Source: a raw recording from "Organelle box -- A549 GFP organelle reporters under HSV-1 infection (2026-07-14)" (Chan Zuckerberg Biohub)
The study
Live A549 human lung adenocarcinoma cells, each well carrying one GFP-tagged organelle marker, are left uninfected or infected with mCherry-tagged herpes simplex virus 1 (HSV-1) at MOI 3 and imaged on a spinning-disk confocal every 3 h.

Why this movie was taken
It is one field of many (18 uninfected, 32 infected for this marker), here an uninfected control from well B3; it was not chosen for what it shows. Four panels show the same field. Top left: GFP, labelled by the archive as ATG101 (autophagosome formation sites). That name is doubtful: the pattern matches EDC4 (P-bodies) on its other plates, so two lines may have been swapped. Top right: label-free phase, one plane. Bottom left: the virus's mCherry channel, one plane. Bottom right: Hoechst (DNA), one plane. Seven frames, at 0, 3, 6, 9, 12, 15 and 18 h after virus was added to the infected wells; 0.351 µm per pixel. GFP is a maximum projection that may not span the whole cell depth. Fluorescence uses gamma 0.7 and fixed contrast; the brightest parts can saturate. There is no correction for bleaching, drift or focus. Cells can move, divide or detach unseen between frames.

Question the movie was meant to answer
Without virus, how do the GFP marker's pattern, the cells and their nuclei look over 18 h, as a baseline for the infected wells?

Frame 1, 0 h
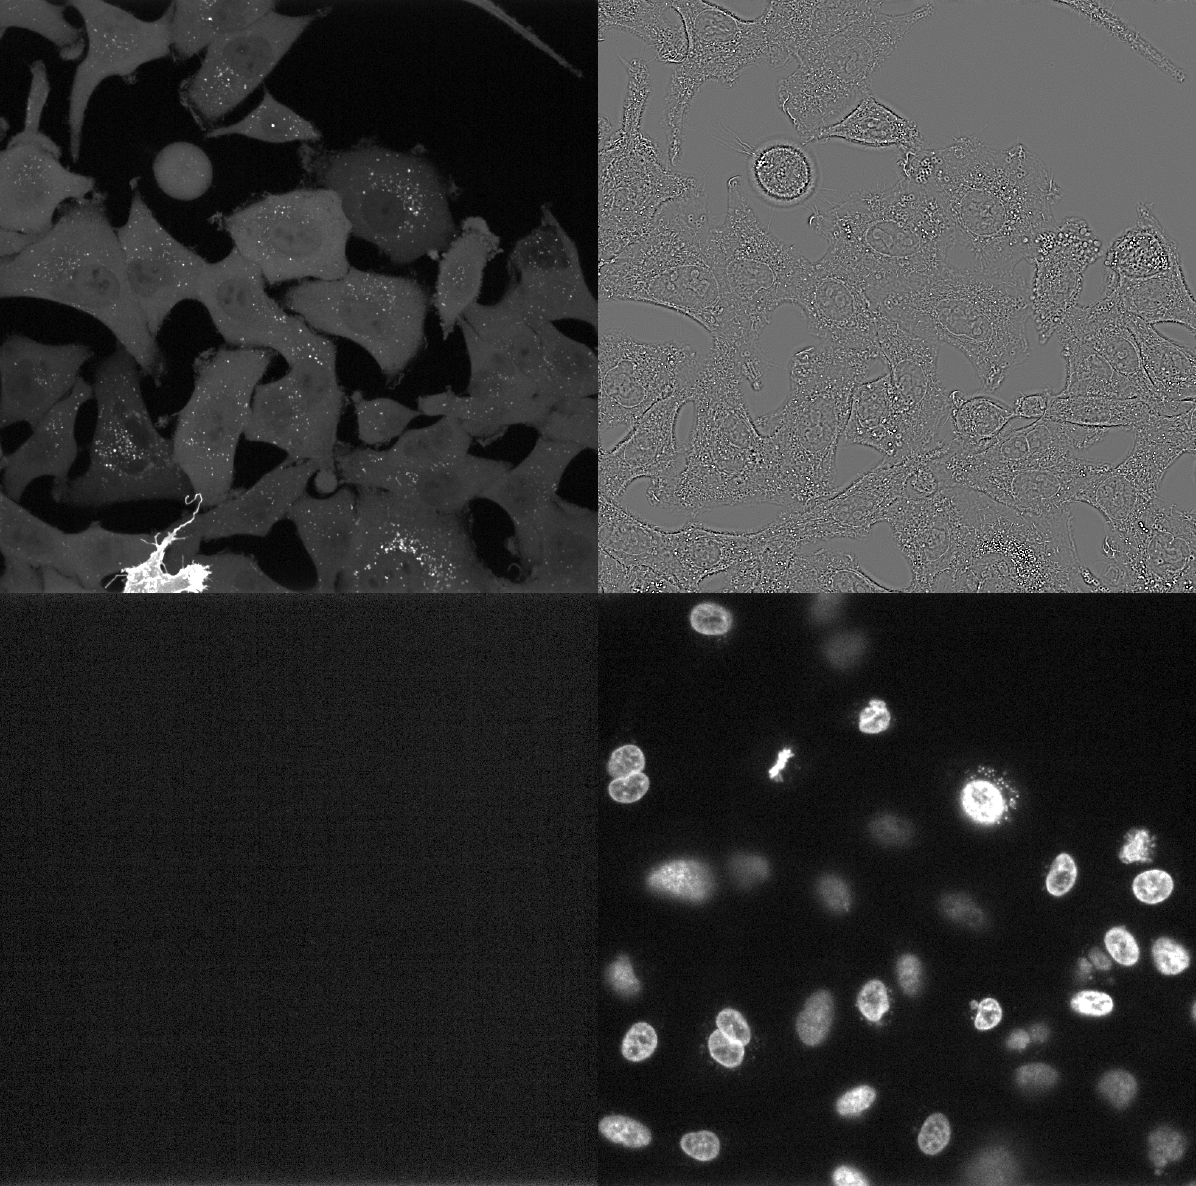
These are A549 lung carcinoma cells, an adherent, cycling epithelial line, growing without virus as the baseline for HSV-1-infected wells. The GFP protein divides between a diffuse cytosolic pool and small foci. If it is ATG101, foci would mark sites where the ULK1 complex starts autophagosomes; if it is EDC4, they would be P-bodies, condensates of mRNA and decapping factors. Many scattered compact dots over an even cytosol fit P-bodies well, but shape alone cannot settle identity. The series asks how stable this partition is through ordinary growth and division.

The population is spread, subconfluent and proliferating. One rounded cell held by retraction fibres carries a metaphase plate, and its GFP is smooth, without clear foci. P-bodies are known to disperse in mitosis and autophagy initiation is damped there, so either identity fits. An irregular chromatin mass in another rounded cell may be prometaphase or early death. The mCherry channel is empty, as expected without virus.

Cells already differ: a few have dim cytosol and coarse perinuclear puncta. In one, Hoechst-positive specks occupy the same region, so some puncta may be lysosomal or autofluorescent. Touching nuclear pairs and small nuclear fragments suggest binucleation and missegregation. One saturated, ragged GFP-bright cell is probably an extreme expresser or dying.

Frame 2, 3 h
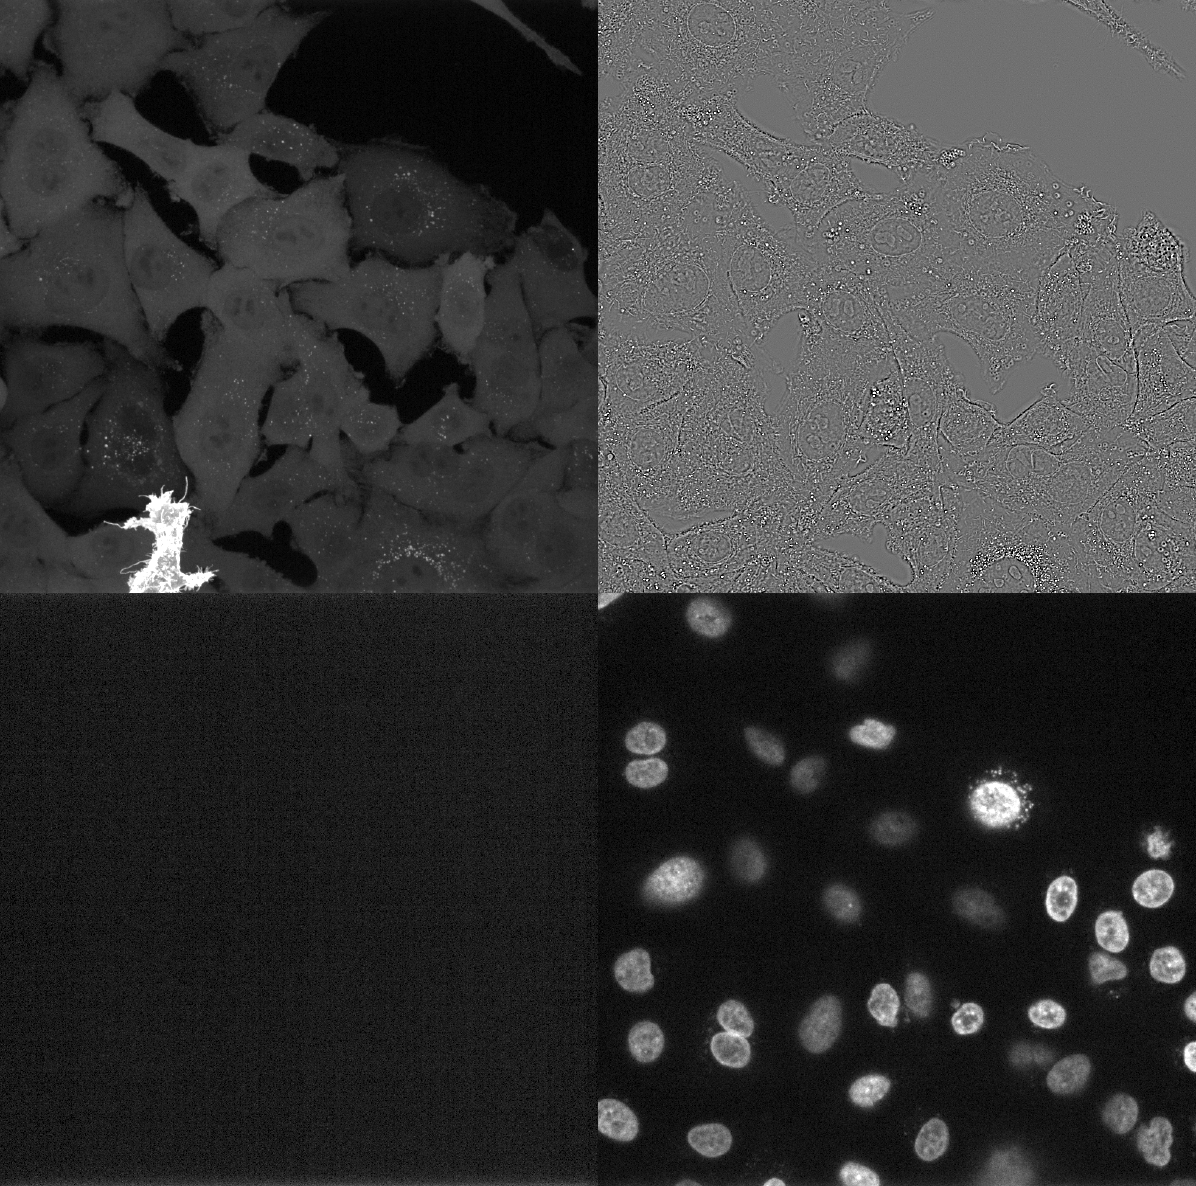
The metaphase cell has divided. Its chromosome plate and rounded body are gone, and two similarly sized interphase nuclei lie nearby in flattened, neighbour-contacting cells, almost certainly its daughters. One daughter already has a small cluster of foci beside its nucleus while the other is still nearly smooth, so foci are returning unevenly. In other human cells P-bodies dissolve at mitotic entry and re-form from late cytokinesis (PMC3534667).

Across the sheet cells have spread into former gaps, which shrink from about 37% to 23% of the field. Foci fall by about two thirds per unit of cell area, over cytosol about 14% dimmer. Other uninfected fields in both wells, and an infected one, also lose half to three quarters of their foci in this interval, so the fall is a shared early response or imaging effect. Stress is known to raise P-body numbers (PMC3088712), so foci may be dissolving as cells recover from handling; thinning, bleaching or focus could contribute. The coarse perinuclear puncta in the dim cells persist but fade too, so they are not clearly a more stable compartment.

The irregular chromatin mass stays ragged and looks smaller in a granular, rounded cell, favouring death over normal prometaphase. The GFP-bright cell has remodelled its body and processes, so it is probably alive. The paired nuclei remain close, consistent with binucleation. mCherry stays empty.

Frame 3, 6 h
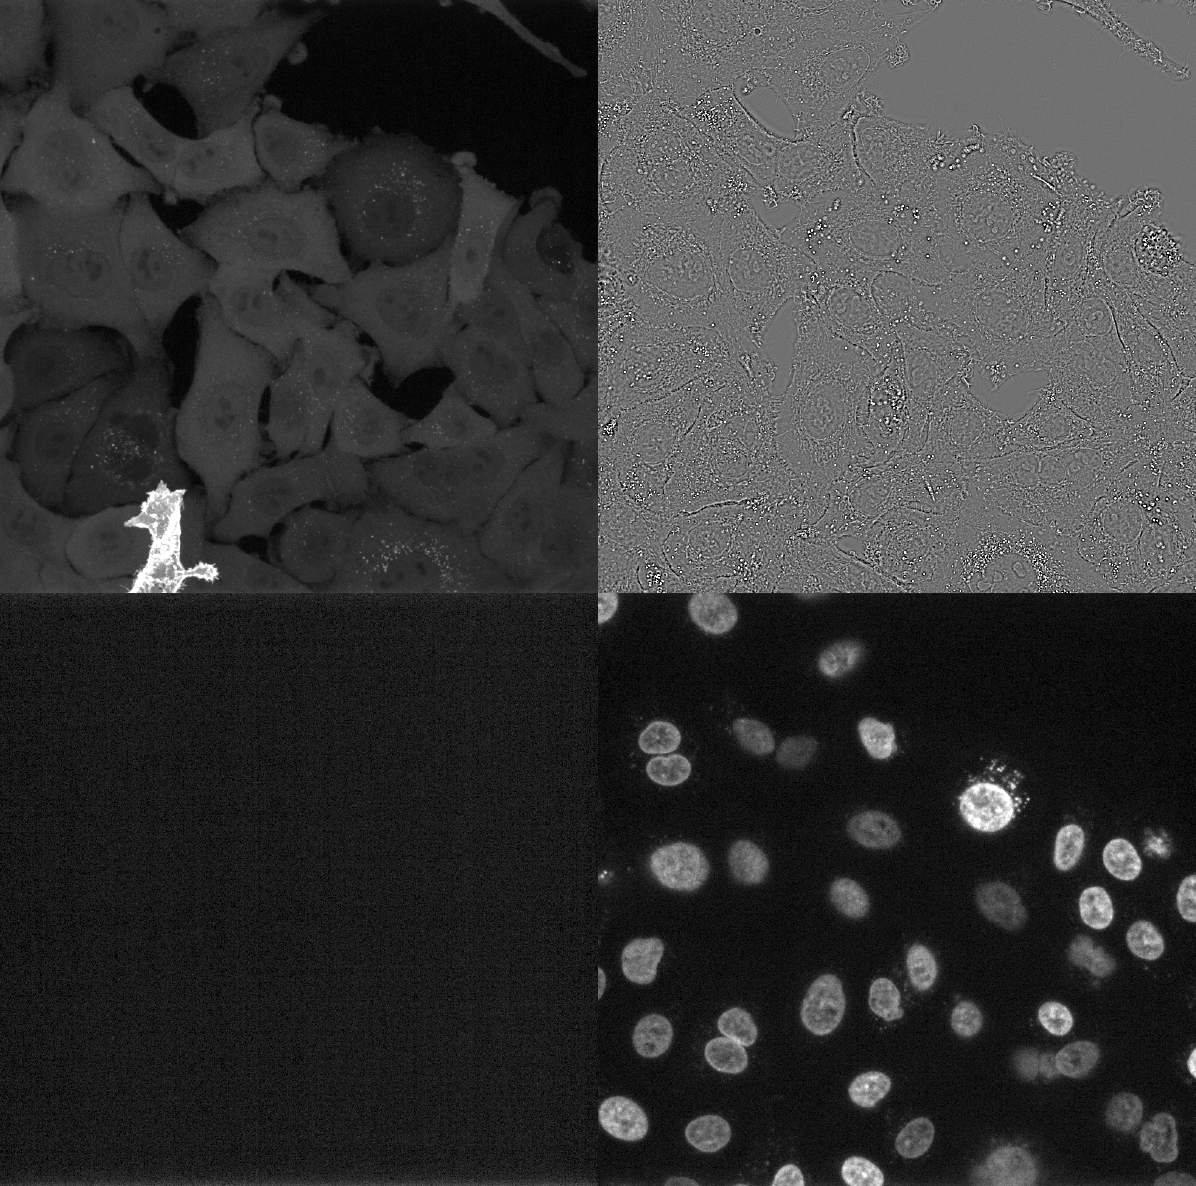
The sheet is still rearranging without virus, and its cells keep crawling and packing together. One GFP-brighter cell, compact at 3 h, has elongated and carried its nucleus about 18 µm toward the free edge, while neighbours narrow several gaps. No clear mitotic figure is present, though a division could fall between samples.

Most cells keep smooth cytosolic GFP with sparse, fine foci, so the decline seen by 3 h has not reversed. This fits a low-stress P-body state but does not settle the marker's identity. The dim cell near the edge has drawn in its protrusion to become nearly circular. Its coarse GFP puncta remain beside the nucleus, and its Hoechst specks have shifted into a looser cluster on the same side. The specks are probably mobile vesicles such as lysosomes holding dye. Only a minority of the GFP puncta coincide with them, so some puncta may be lysosomal or autofluorescent while the rest could still be P-bodies.

In the dim binucleate cell a round GFP-excluding space, probably a vacuole, is visible beside one nucleus. The ragged chromatin mass is smaller and dimmer, further favouring death. Touching nuclear pairs persist, as in binucleate cells. mCherry remains empty.

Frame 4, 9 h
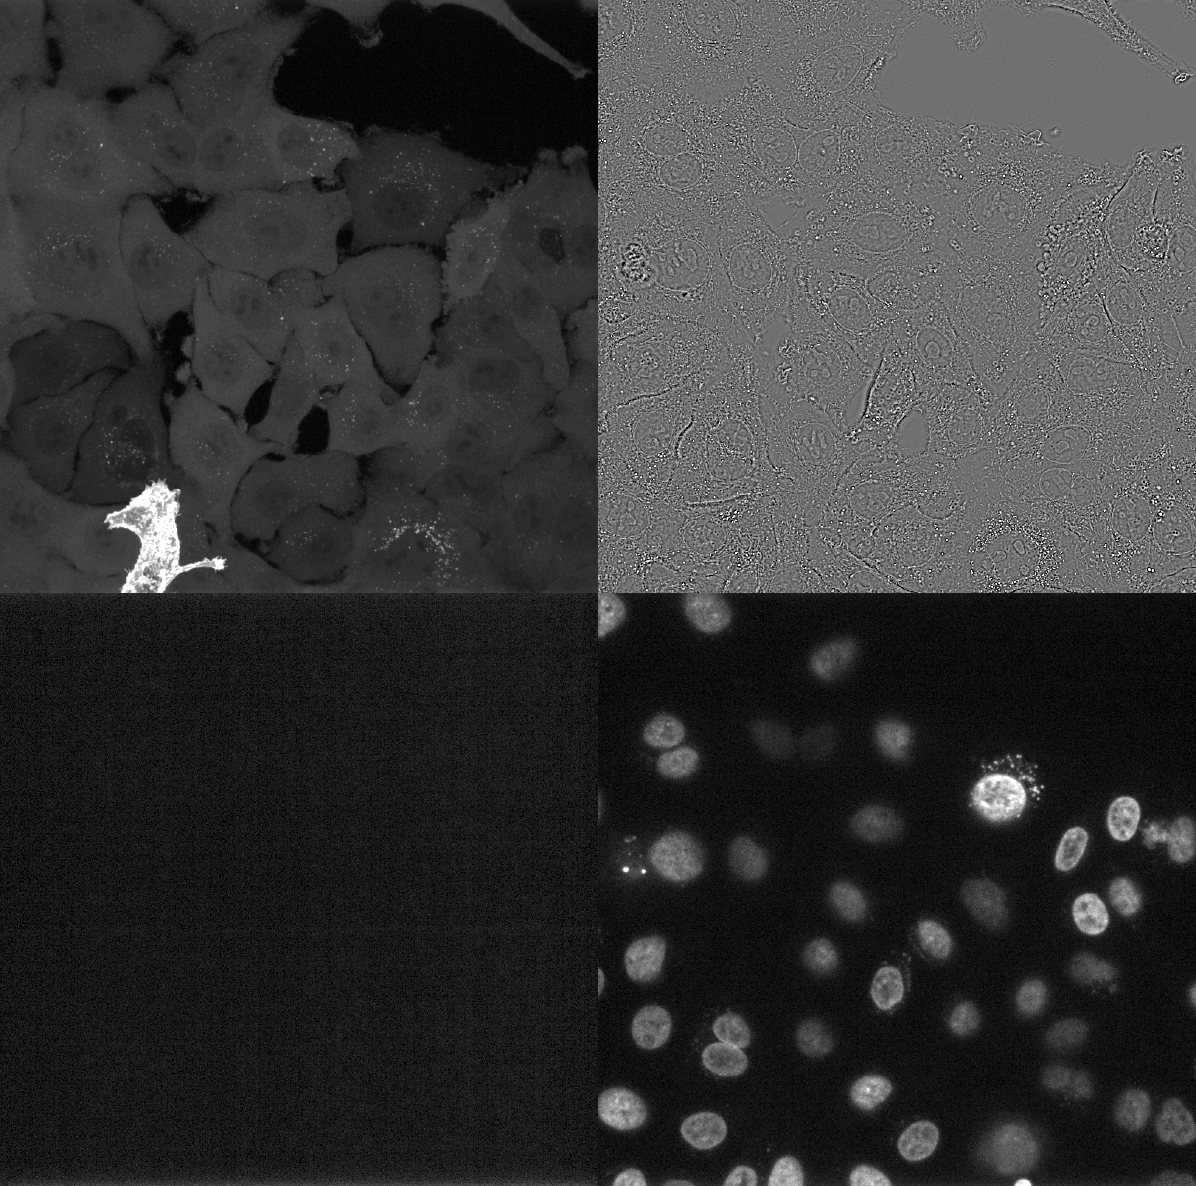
The uninfected sheet has gone through another division. The large oval nucleus in the elongated cell bordering the central gap has been replaced by two smaller, similarly sized nuclei in separate, flattened cells, almost certainly its daughters. Mitosis and respreading therefore fit between samples. The daughters' GFP is mostly cytosolic with a few fine foci. Several neighbours show clearer scattered foci than at 6 h, but many nuclei have blurred at the same time and another field of this well shows no such rise, so a shifted focal plane is a likelier cause than new assembly. The early decline has levelled off.

The dim-GFP cell near the free edge has respread after drawing into a disc, with one intact nucleus, so it did not divide. Its perinuclear puncta and Hoechst specks stay together. The round vacuole-like space in the dim binucleate cell persists. Cells have closed some gaps while opening others.

The ragged chromatin persists in a GFP-poor area within or beneath a spreading neighbour, perhaps being engulfed. Compact Hoechst specks in a granular body elsewhere are probably apoptotic debris. The blurred nuclei also limit chromatin comparison. mCherry remains empty.

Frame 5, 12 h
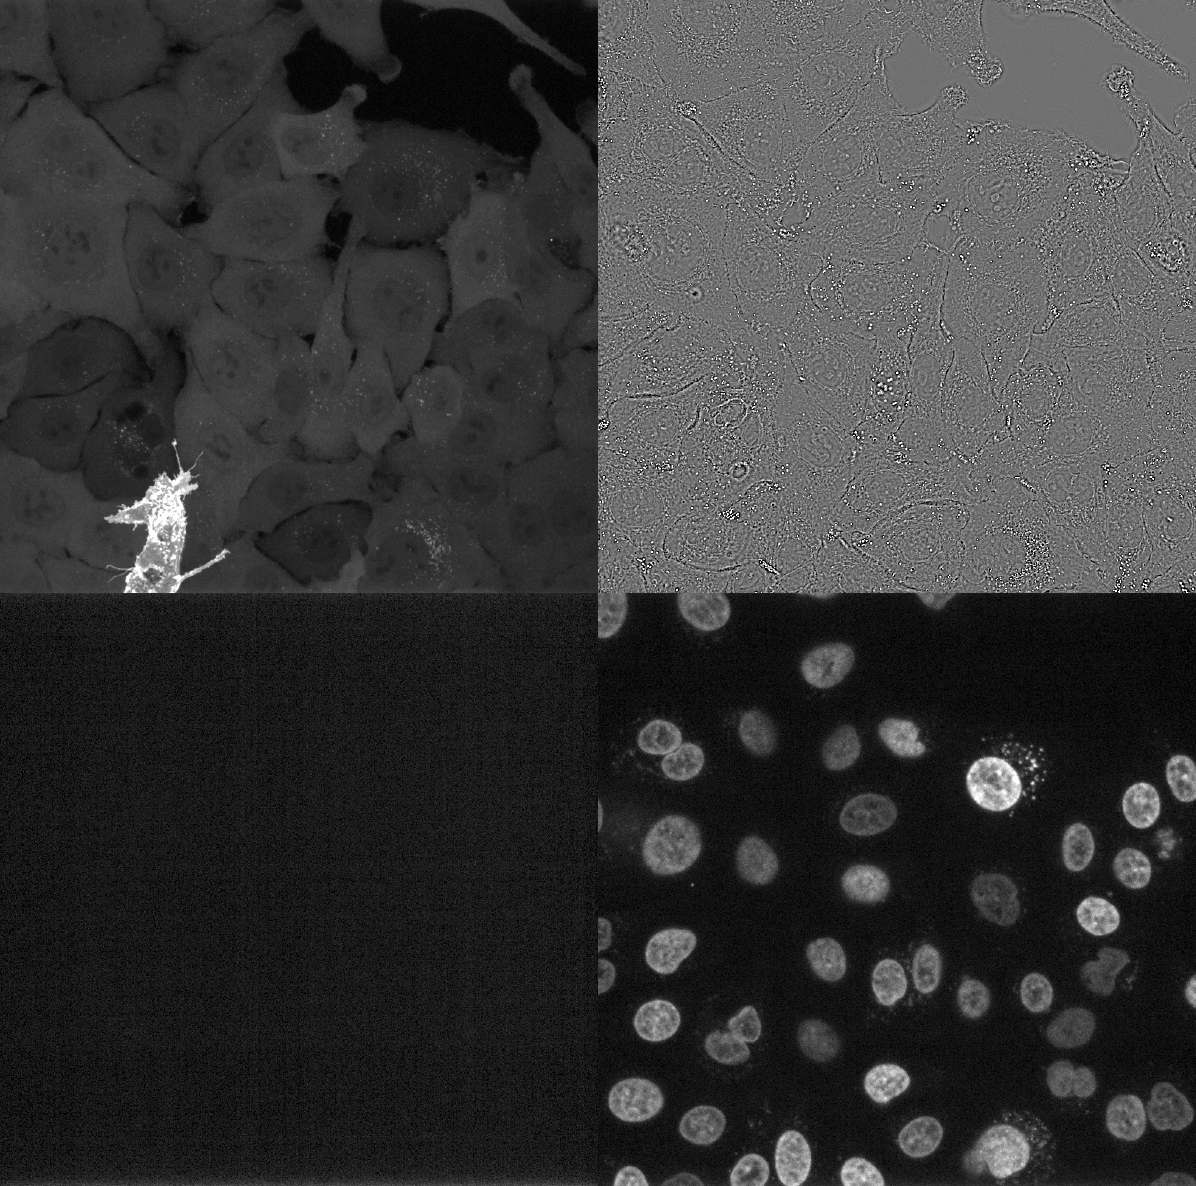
The uninfected sheet is consolidating by migration. Interior nuclei can be matched with no clear division, while neighbours seal the small central gaps and cells at the large gap extend knob-ended protrusions. Beside the opening one nucleus has advanced about 20 µm, if the nearest match is right. The ragged chromatin stays as a dimmer remnant, fading faster than a neighbouring nucleus, which suggests continued degradation. It lies in a GFP-poor granular body still hemmed in by spread cells, so engulfment and simple overgrowth both remain possible.

Fine foci look sparser in many cells, but nuclei are sharper and other uninfected fields show no dip at this time, so this is probably focus rather than dissolution. In the lowest dim cell, coarse GFP puncta have gathered to one side of the nucleus, where Hoechst specks now show too; some coincide, which favours lysosomes for that part. In the dim binucleate cell, the GFP-excluding space seen earlier has enlarged and others have appeared, probably vacuoles, alongside newly wedge-shaped nuclei that they may be compressing.

Sharper focus reveals notched and bilobed nuclei, so irregular nuclear shape belongs to this virus-free baseline. The GFP-bright cell has sprouted thin processes. mCherry remains empty.

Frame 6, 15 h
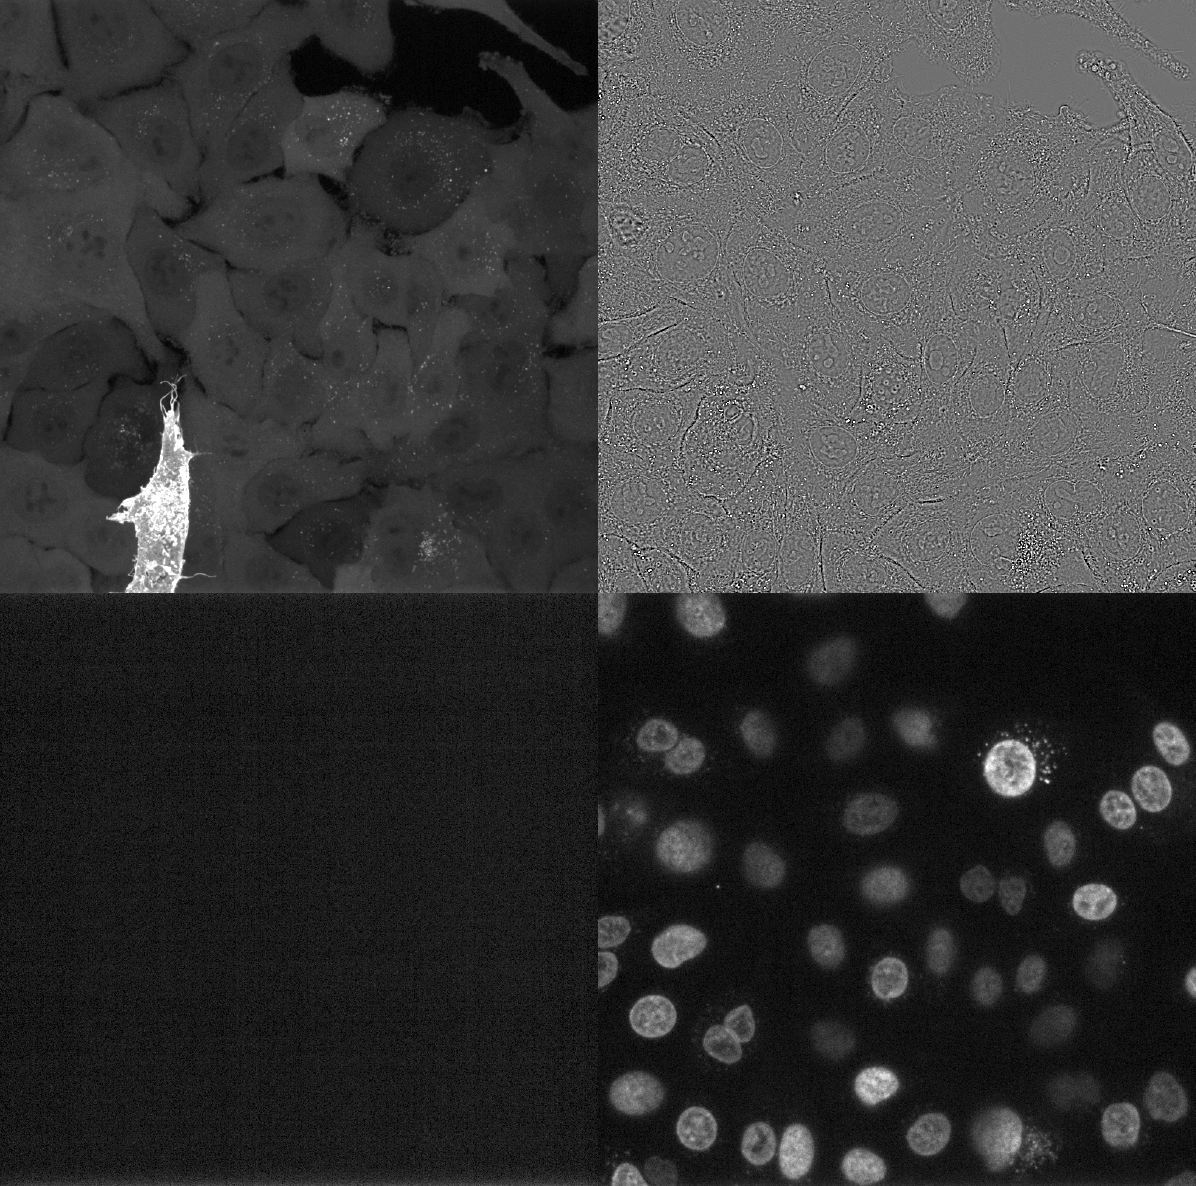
The uninfected sheet keeps cycling. A central cell's large, dim nucleus has been replaced by two smaller, equally dim nuclei side by side, almost certainly from a third division completed between samples. One daughter already carries a tight cluster of sharp GFP foci over its nucleus and the other only a few, so if mitosis dispersed them, some have re-formed within 3 h, unevenly.

Foci look clearer in many non-dividing neighbours too, but nuclei are blurred again. Since 3 h, foci have looked clearest when nuclei were least sharp, and other uninfected fields rise and fall at different times. A changing focal plane therefore explains the swings better than synchronous assembly and loss.

Migration continues. Two of the knob-ended protrusions beside the large gap have been drawn in or spread, while a third keeps a ruffled tip. The dim-GFP edge cell has become disc-like again without dividing, its Hoechst specks still beside the nucleus. The ragged chromatin and its granular body are gone, through detachment or clearance. In the binucleate cell one vacuole-like ring persists in the label-free view, smaller and hardly visible in GFP, and the other has gone. The GFP-bright cell has elongated, with fine branches at its tip. mCherry stays empty.

